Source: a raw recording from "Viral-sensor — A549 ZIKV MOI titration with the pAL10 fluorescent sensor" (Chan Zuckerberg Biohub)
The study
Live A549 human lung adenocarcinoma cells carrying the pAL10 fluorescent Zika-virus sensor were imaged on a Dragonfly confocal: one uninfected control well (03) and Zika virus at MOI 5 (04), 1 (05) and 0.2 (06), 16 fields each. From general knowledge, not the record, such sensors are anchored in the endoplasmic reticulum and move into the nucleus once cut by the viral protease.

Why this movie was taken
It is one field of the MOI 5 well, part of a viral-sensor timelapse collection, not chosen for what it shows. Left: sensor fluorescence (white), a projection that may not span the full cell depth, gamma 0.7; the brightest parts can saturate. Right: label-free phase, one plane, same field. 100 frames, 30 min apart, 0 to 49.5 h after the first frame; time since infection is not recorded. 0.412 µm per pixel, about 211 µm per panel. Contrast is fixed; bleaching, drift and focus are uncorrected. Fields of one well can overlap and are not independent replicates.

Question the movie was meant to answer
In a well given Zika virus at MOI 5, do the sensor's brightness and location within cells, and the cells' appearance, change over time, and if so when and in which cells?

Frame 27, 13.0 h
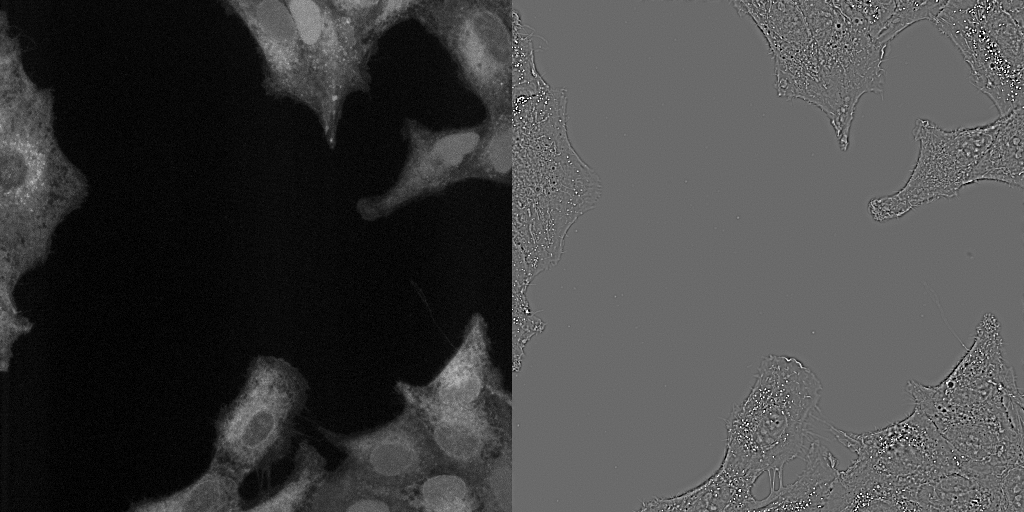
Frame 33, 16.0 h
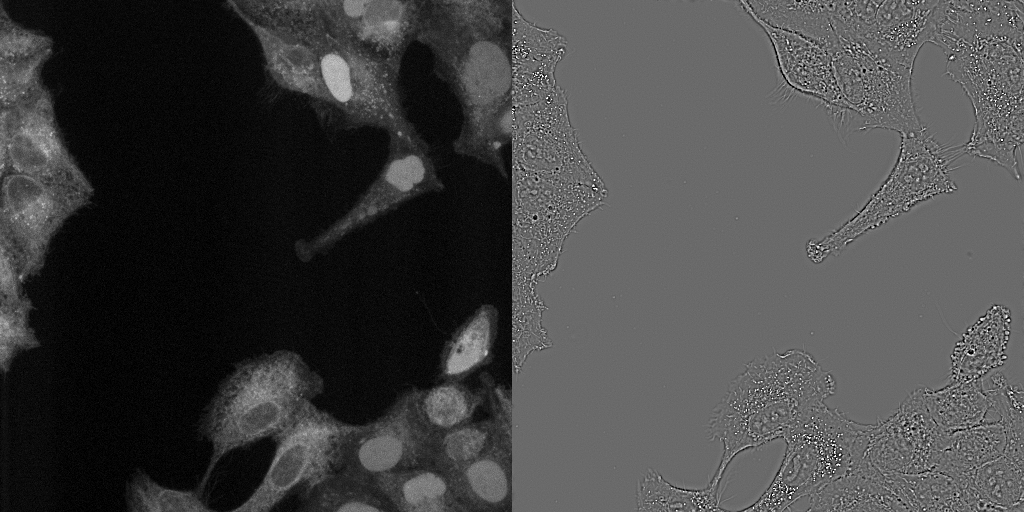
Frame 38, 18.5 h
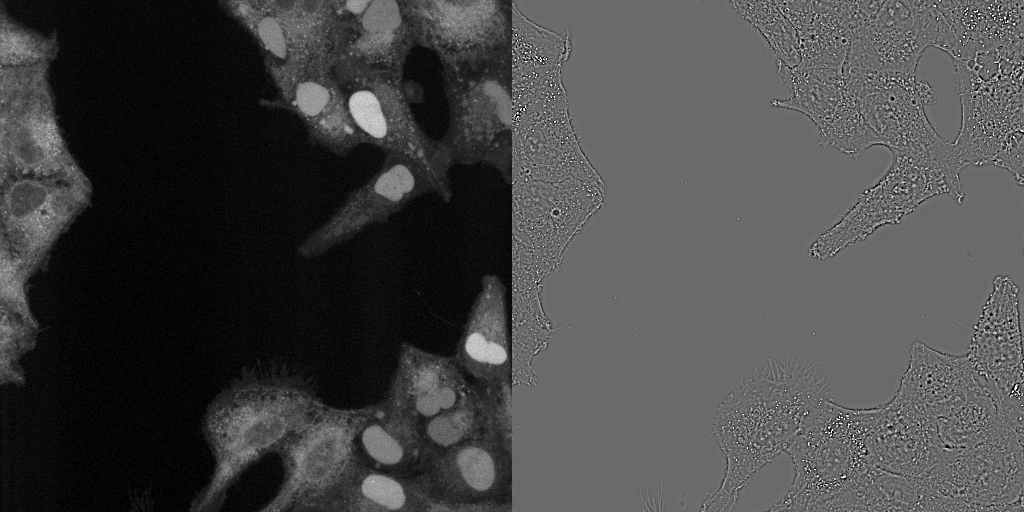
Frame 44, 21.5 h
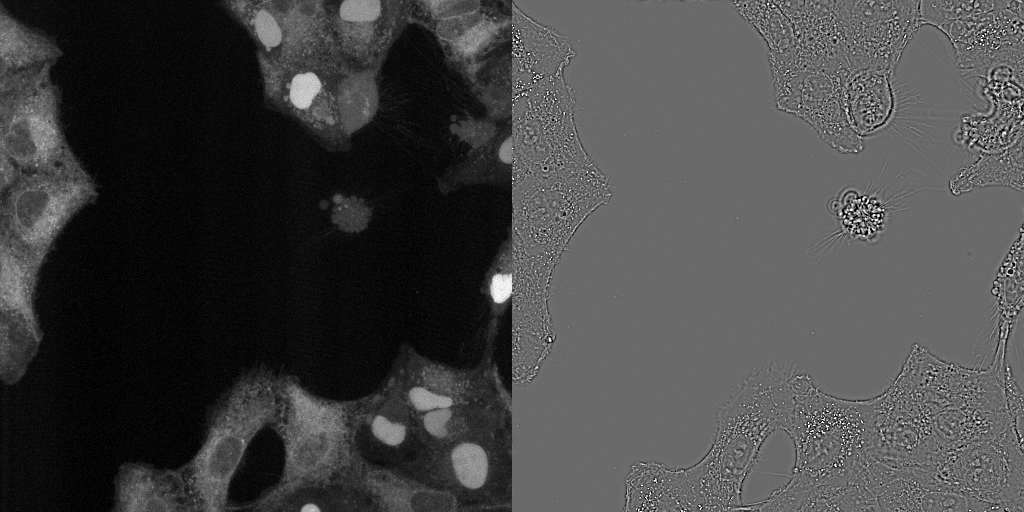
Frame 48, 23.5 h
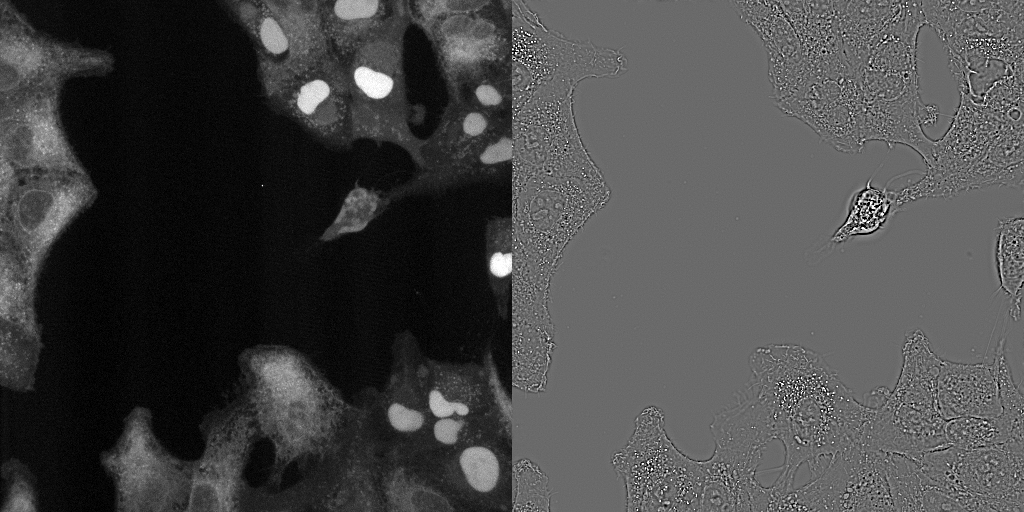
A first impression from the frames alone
Onset of sensor release may fall into two waves about 20 h apart. Several cells gain nuclear excess between about 12 and 18.5 h. The two late onsets followed directly in resident cells fall close together, at about 33.5 to 38 h. The notes explain late release as slow protease build-up. A gap of this length also fits a second round: cells missed at first are infected by progeny from the first wave and then need their own lag. The late cells sat beside early responders for many hours. The number of cells is small, and cells entering the field already bright have unknown onset times.

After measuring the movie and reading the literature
Early infection wave clear; second wave not established
In cells given Zika virus at MOI 5, 51 of 62 scored sensor releases came between about 10 and 20 hours of filming and 11 came later, between 25 and 48 hours, but too few and too unevenly searched to say whether the late ones are a second wave.

No test that separates re-infection from slow primary infection could be run. The question here is only whether release times form two waves.

The sensor begins in the cytoplasm around a dark nucleus and fills the nucleus on release. The two late events named by the first reader are real. The reticulated cell has a nuclear-to-cytoplasmic ratio near 0.6 until 31.5 h and passes 1 at 33 h. The spotted cell is dark until about 33.5 h and reaches 1.13 by 38 h, though two of its earlier readings are raised, probably by neighbours. Nine early onsets in the same field fall at 11.5-18.5 h.

Across four fields of one well, 51 of 62 hand-scored onsets lie at 10.5-20 h and 11 at 25-48 h. Seven of the 11 come from one field, two others are weak, and I searched some fields harder than others. The late times are compatible with an even spread (p = 0.66), but 7 of 11 lie between 29.5 and 39 h, so a loose cluster is not excluded. Two random late onsets would fall within 3 h of each other one time in five. No listed onset lies between 20 and 25 h, but three nuclei detected at 22-23.5 h were left out as following division.

Counts of bright nuclei level off in two of four fields. In the main field they step up again at 32.5 h, and in 003002 they climb slowly. In the main field only two onsets underlie that step; the rest are daughters, arrivals or re-detections. In the densest field about 15 cells remain dark at the end against about 20 at 22 h, while seven converted.

In the MOI 0.2 field one cell lit at 15.5 h and was lost by 34 h, with no neighbour in view lit by 49.5 h. This single cell is no test of dose. The one uninfected field opened showed no release.

Projection did not create the two late releases, since signal moves inside one cell while its neighbours stay unchanged. It can hide faint onsets where cells overlap, and pooling fields can blur local timing.

An early wave is therefore firm for this well, late onsets are firm in two fields, and a discrete second wave is not established. Re-infection, slow build-up and bystander protection are untested. The nearest paper opened, PMC5850402, already reports a rise over 28 h, a plateau and surviving negative cells in A549. The late per-cell onsets are what remains. Scoring all fields and doses, with entry blocked after adsorption, would decide.

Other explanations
1) Discrete second round from progeny, about 0.25. Test needed: entry block or neutralisation after adsorption, and onset scoring over all fields and MOIs; not run. For: 7 of 11 late onsets in 29.5-39 h, medians 22.5 h apart, late cells sat beside early responders. Against: onsets also at 25, 45.5, 46.5 (weak) and 48 h; about 15 dark cells remain at 49.5 h in 000001. MOI 0.2: the single responder (onset 15.5 h) is last seen intact at frame 68 and as a fragment at frame 69 (34 h); no neighbour in view lit by 49.5 h. One cell in one field cannot test whether the second wave grows as MOI falls.
2) Slow protease build-up after primary infection, a continuous tail. Test: onset against measured infection time; not available. For: lognormal not rejected, gradual release in the spotted cell. Against: no listed onset at 20-25 h, itself insecure.
3) Interferon protection limiting later infection. Test: interferon-receptor block; not run. Compatible with A549 biology (PMC7290589) only.
4) Imaging or counting artefact. The two main late onsets are not explained by it: signal moves within the cell while neighbours do not, below saturation. But division, arrivals and re-detections inflate late counts, overlap in the projection can hide or delay a faint onset, and pooling four fields can blur field-specific timing.

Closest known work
Nearest: PMC5850402 (passages opened). Zika-cleavable ZIKV-NLS-GFP reporter in A549, MOI 10, live imaging. Nuclear signal first seen at 9.5 h (PR) or 8 h (Dakar); the fraction of nuclear-GFP cells rises within 28 h and then plateaus; cells without nuclear GFP persist, fewer than 10% dying by 40 h. Same: early rise, persisting negatives, cell line. Differs: reporter, MOI, known infection time; the passages I read give no per-cell onset distribution or second wave. Left as new: only a short per-cell list that includes late onsets.
PMC9640912 (passages opened): ER-anchored FlavER, dengue in U2OS; translocation from about 8 h, half-maximum about 14 h; imaging lasted about 20 h, too short for a late group.
PMC7290589 (passages opened): interferon restricts Zika over 100-fold in A549; no single-cell timing in the passages read.
PMC8100109 (search abstract only): single-cell timing model for poliovirus.

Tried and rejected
First detector script ended without output. Automatic track starts rejected as onset times after strips showed divisions, arrivals, re-detections and debris. Three 22-23.5 h detections in 000001 excluded by judgement as following division; this affects the gap. Uninfected detections were short, low-contrast false hits. Folder other8 was not opened by me; a script copied it but no result from it was used. The check of the 46.5 h cell in 003002 failed, calls exhausted. Withdrawn from my first version: a single rise in all four fields, late onsets in 4 of 4 fields as firm, no sign of clustering, and division before release in two cells.

